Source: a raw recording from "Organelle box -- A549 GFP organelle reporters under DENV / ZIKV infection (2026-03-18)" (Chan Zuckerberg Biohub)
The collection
Live A549 human lung adenocarcinoma cells, each well carrying one of six GFP-tagged organelle markers, were imaged in 3D every 6 h on a spinning-disk confocal, in two uninfected wells, one Dengue-infected and one Zika-infected. The layout allows organelles to be compared with and without infection; the record states no specific hypothesis.

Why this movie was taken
It is one uninfected control field, from well B1; the MAP4 set has 18 uninfected, 9 Dengue and 9 Zika fields. It was not chosen for its content and may be uneventful. Left: GFP-tagged MAP4, a microtubule marker, as a maximum projection that may not span the whole cell depth, shown at reduced size with gamma 0.7 and fixed contrast; the brightest parts can saturate. Right: label-free phase reconstructed from brightfield, one plane. Nuclear and membrane predictions are not shown. Scale 0.353 µm per pixel. There are only four frames, at 0, 6, 12 and 18 h after the first, so cells can move, divide or detach unseen between them. Filming began a few hours after virus was added to the infected wells. Bleaching, drift and focus are uncorrected. Fields of one well may overlap and are not independent replicates.

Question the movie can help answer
Without virus, how do the MAP4 signal, cell shape and cell number look over 18 h, and what changes, if anything?

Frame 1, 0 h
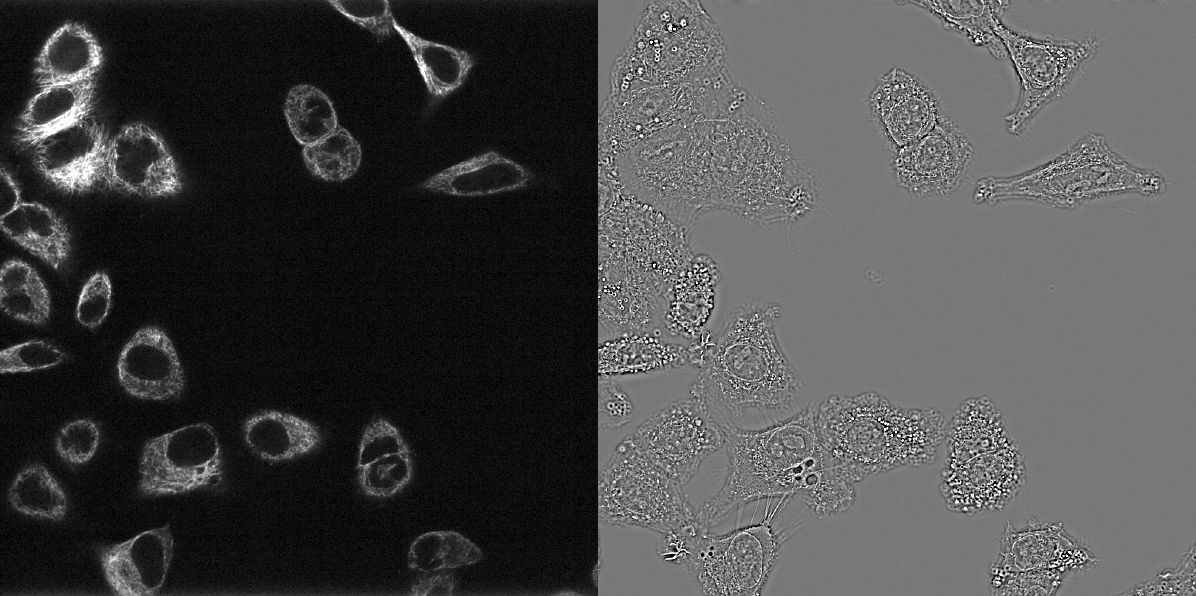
These A549 cells, an epithelial line from a human lung tumour, are in interphase, attached and spread, with open substrate to move and divide into. MAP4 binds along microtubules and stabilises them; in other cells phosphorylation makes it detach (PMC6743305), as is thought to happen at mitosis. Microtubules carry organelles and vesicles, help maintain cell polarity, and rebuild into a spindle at division. This uninfected well shows how that network changes with growth and time alone, the baseline for judging Dengue or Zika effects.

MAP4-GFP decorates a fine meshwork that wraps each nucleus and is largely excluded from it, and no cell shows a clear spindle. One cell's filaments skirt small round holes beside the nucleus, where phase shows vacuole- or droplet-like bodies, so large organelles displace the array. One cluster is much brighter than its neighbours, probably from unequal expression or cell thickness. Phase shows flat margins reaching well beyond MAP4, which covers only about half of the cell area, so the projection probably misses the thin, low periphery. In phase the left-hand cells already form a continuous sheet, although MAP4 makes them look separate.

Shapes range from broad, contacting cells to a spindle-shaped cell with two drawn-out ends, consistent with migration. Fans of fine straight fibres join the vacuolated cell to neighbours above and below, probably retraction fibres or tethers left as edges pulled back. A tightly apposed, similar-sized pair may be recent sisters, though no division was seen.

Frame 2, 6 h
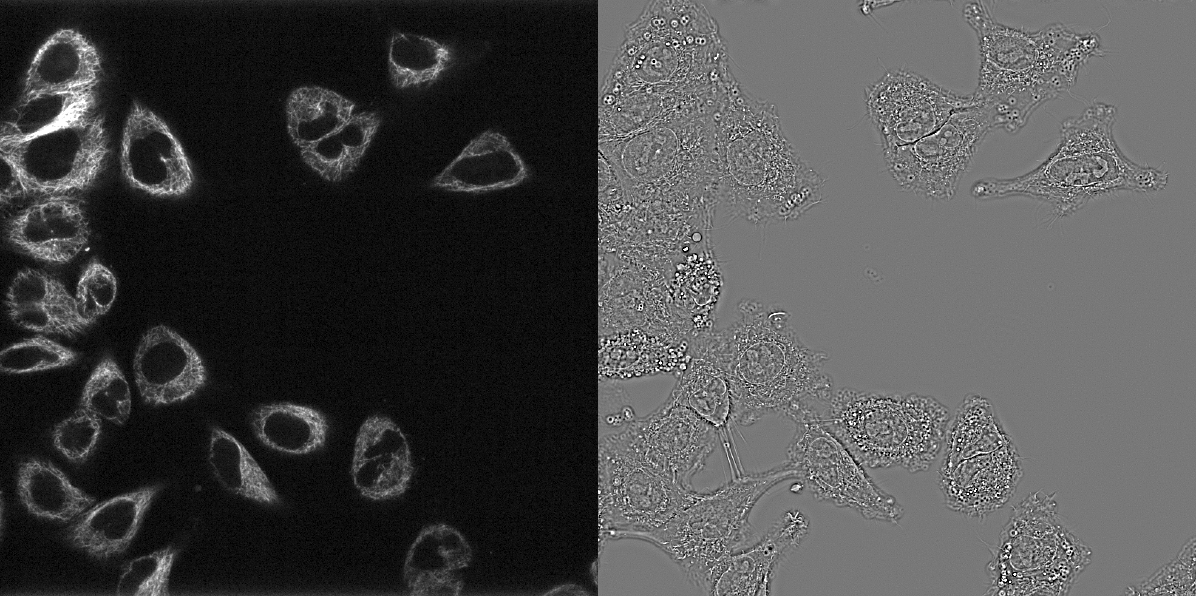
The cells stayed in interphase but kept reshaping and rearranging. In the lower-left group, the vacuolated cell is no longer recognisable, and about two more MAP4-positive outlines occupy the area, although the field's total hardly rises (about 25 to 26). Division, in-migration or both could explain this: mitosis in cultured human cells usually takes about an hour, so it could fall between frames. No spindle or rounded mitotic cell is visible.

The apposed pair remains together but has flattened and become more angular, now touching the cell above. That fits sisters spreading after division, without proving it. The spindle-shaped cell has drawn out a third point while its two ends stayed put, so it is probing rather than travelling, which weakens my migration reading. The fibre fans of 0 h have gone or moved: a bundle of straight strands about 19 µm long now joins a newly appeared wedge-shaped cell to the broad cell below. The strands lack visible MAP4, so they are probably actin-based retraction fibres or tethers, or hold microtubules outside the projection. Such links therefore turn over within hours as edges retract and cells shift.

MAP4 meshworks persist throughout. The bright cluster has dimmed by roughly a seventh, while other cells held within about a tenth, some slightly brighter. Bleaching across the field is therefore an unlikely cause; local changes in cell height or focus fit better.

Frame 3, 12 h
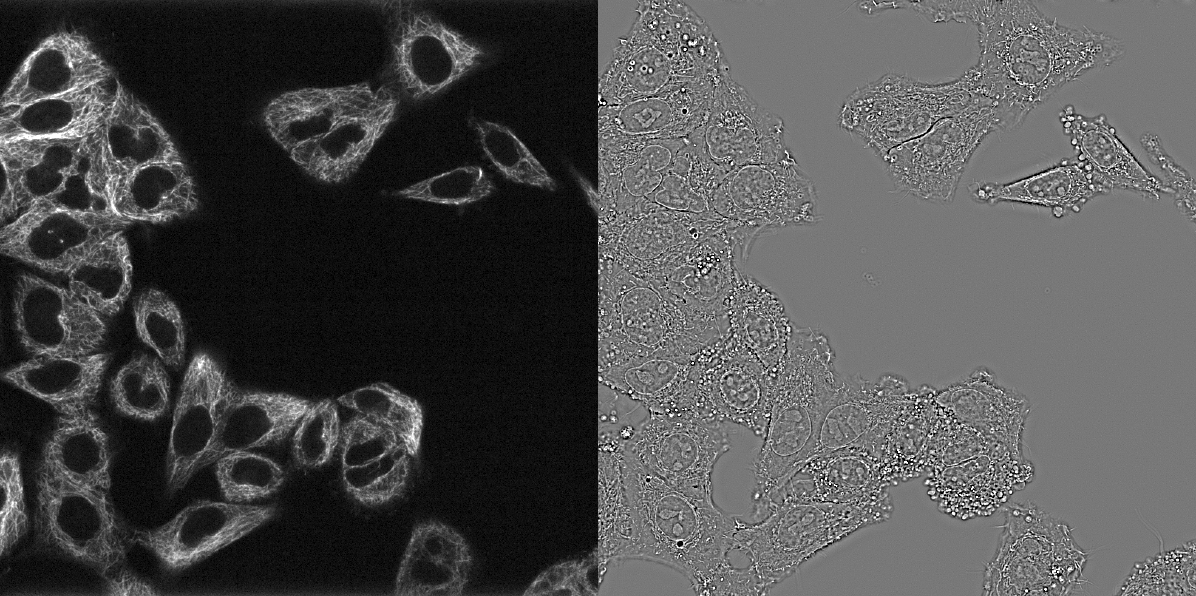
The population is growing and packing together: MAP4-positive outlines rise from about 26 to 32, and cells occupy nearly half of the field in phase. The left-hand sheet, already continuous in phase, now joins the lower row more broadly. Division probably contributes. The three-pointed cell's place is taken by two slim, similar-sized cells with blebbed margins, touching at one end and together still holding the old cell's tips, so they look like recent sisters. At the free edge of the bright cluster, two cells likewise share the outline and outer tip of what was one. No spindle was caught, and in-migration also adds cells: one has entered at the right edge. The granular lower cell persists, recognisable by MAP4 strands across its nuclear region, and now abuts other cells; whether those moved in or were born nearby is not visible.

The straight tethers are gone as the lower cells rearranged, so they were temporary.

MAP4 arrays reach nearer the phase margins, notably in the still-apposed pair, and now cover about three quarters of cell area, up from just over half. Brightness within the arrays barely changed, and other uninfected fields widen over the same interval, so cells may have flattened or the projection may include more basal microtubules; new polymer is not shown. In one left-hand cell, MAP4 converges at a nuclear indentation, probably the centrosome region. In another, two MAP4 foci about 5 µm apart lie over the nucleus, possibly separated centrosomes before division, though no centrosome marker confirms it.

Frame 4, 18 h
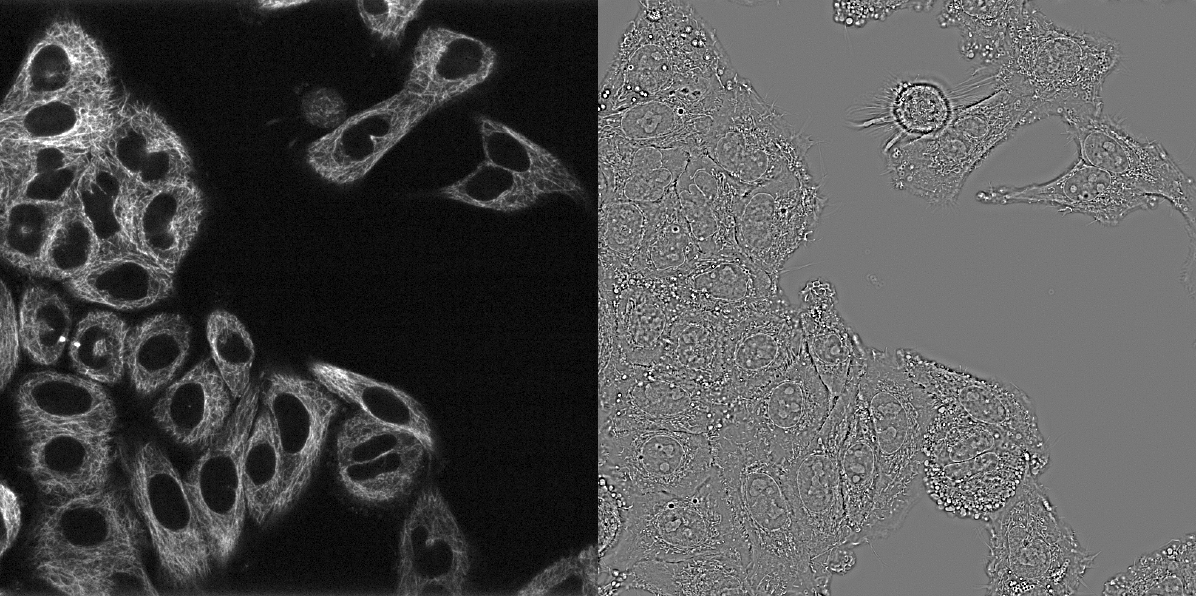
Division now has its most direct support in this uninfected population. In the left-hand sheet, two small neighbouring cells carry compact bright MAP4 spots facing each other across a darker gap, their centres about 5–6 µm apart with faint signal between. These are probably the two microtubule-rich arms of a late cytokinetic bridge. In other cells the midbody's dark zone sits mid-bridge, with cuts about 1 µm to either side (PMC4901327); this gap is wider, so the bridge may be stretched, partly outside the projection or already cut. Both cells already have interphase meshworks around their nuclei, so the cytoplasm probably rebuilds its array before or around final separation.

One cell of the apposed upper pair has apparently rounded up to about 19 µm across, leaving retraction fibres on the substrate. In other cells, focal adhesions disassemble at mitotic entry and leave such fibres (PMC9106588). Its faint MAP4 fills the disc without a nuclear hole, which fits mitosis, but early detachment or death is possible and no spindle resolves, perhaps because the tall cell extends beyond the projected depth. A549 populations double in about 22 h (PMC1368995), so mitosis here would modestly weaken my recent-sister reading of that pair at 0 h.

The slim pair has lost most of its blebs and spread along a shared border, supporting post-division recovery. Lower-row cells have packed side by side, elongated with MAP4 fibres along their long axes. MAP4 coverage of the cells rose only slightly from 12 h, while the occupied area kept growing.

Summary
Uninfected A549 cells grow while remodelling their microtubule array, which MAP4-GFP shows as a meshwork around each nucleus. At 0 h, interphase cells formed a continuous left-hand sheet, in phase, plus loose groups with open substrate around them; the network bent around organelles, and fine fibres already linked some separated neighbours. By 6 h, cells had changed shape and the fibre links had moved. By 12 h, the tethers were gone, two slim cells occupied the outline of one three-pointed cell, and MAP4 reached further toward cell margins. At 18 h, the slim cells had spread along a shared border, the lower cells had packed side by side with lengthwise fibres, and paired MAP4 spots marked a probable cytokinetic bridge. One cell had rounded up on retraction fibres, probably entering mitosis. Growth thus appears to combine division, respreading and crowding.

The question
Partly. Without virus, filamentous MAP4 persists around nuclei in all four frames, and its average brightness within the arrays stays within about a tenth, so strong bleaching is not evident. MAP4 covers about 52, 56, 74 and 78% of the cell area seen in phase at 0, 6, 12 and 18 h. Coverage rises in the other three uninfected fields checked, across both wells, and in one Dengue field, so a change in flattening, focus or projected depth is a likely contributor; this does not establish more microtubule polymer. MAP4 alone also exaggerates how separate the cells were at first. Cells fill about 37, 41, 48 and 56% of the field, and MAP4-positive outlines number about 25, 26, 32 and 35, with the largest gain between 6 and 12 h; this is a rough count that includes edge cells. Count and area rise by a similar factor, 1.4 to 1.5, so growth in cell number, not only spreading, can account for the filling. Simple doubling every 22 h or so, as reported for A549 (PMC1368995), would give about 1.75-fold in 18 h, so division could supply the whole gain. The 18 h bridge supports division, but the six-hour gaps cannot separate it from migration. One field cannot represent the well or show any viral effect.

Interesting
1. The lower granular cell keeps MAP4 strands or a bar across its nuclear region from 0 to 18 h. It could be binucleate after failed cytokinesis, have a deeply cleft nucleus, or be two overlapping cells. Confidence in persistence is moderate; the cause is uncertain. DNA, lamin and membrane labels in 3D would distinguish these.

2. MAP4 fills indentations in several nuclei, visible in some cells from the first frames and clearest at 12 and 18 h. Centrosomal microtubules may press on the nucleus, or the array may occupy folds formed otherwise. The association is fairly clear, the cause speculative. Pericentrin and lamin labels, with brief nocodazole or dynein inhibition, could test it.

3. In the lower group, crowding coincides with elongated cells and aligned MAP4 fibres by 18 h. Packing may orient microtubules, or microtubules may help elongate cells. Some lower cells were already elongated at 12 h beside an open gap, so packing is probably not the only cause. The coincidence is moderately clear; direction is unknown. Imaging every few minutes on confining micropatterns, with and without microtubule depolymerisation, would test which comes first.

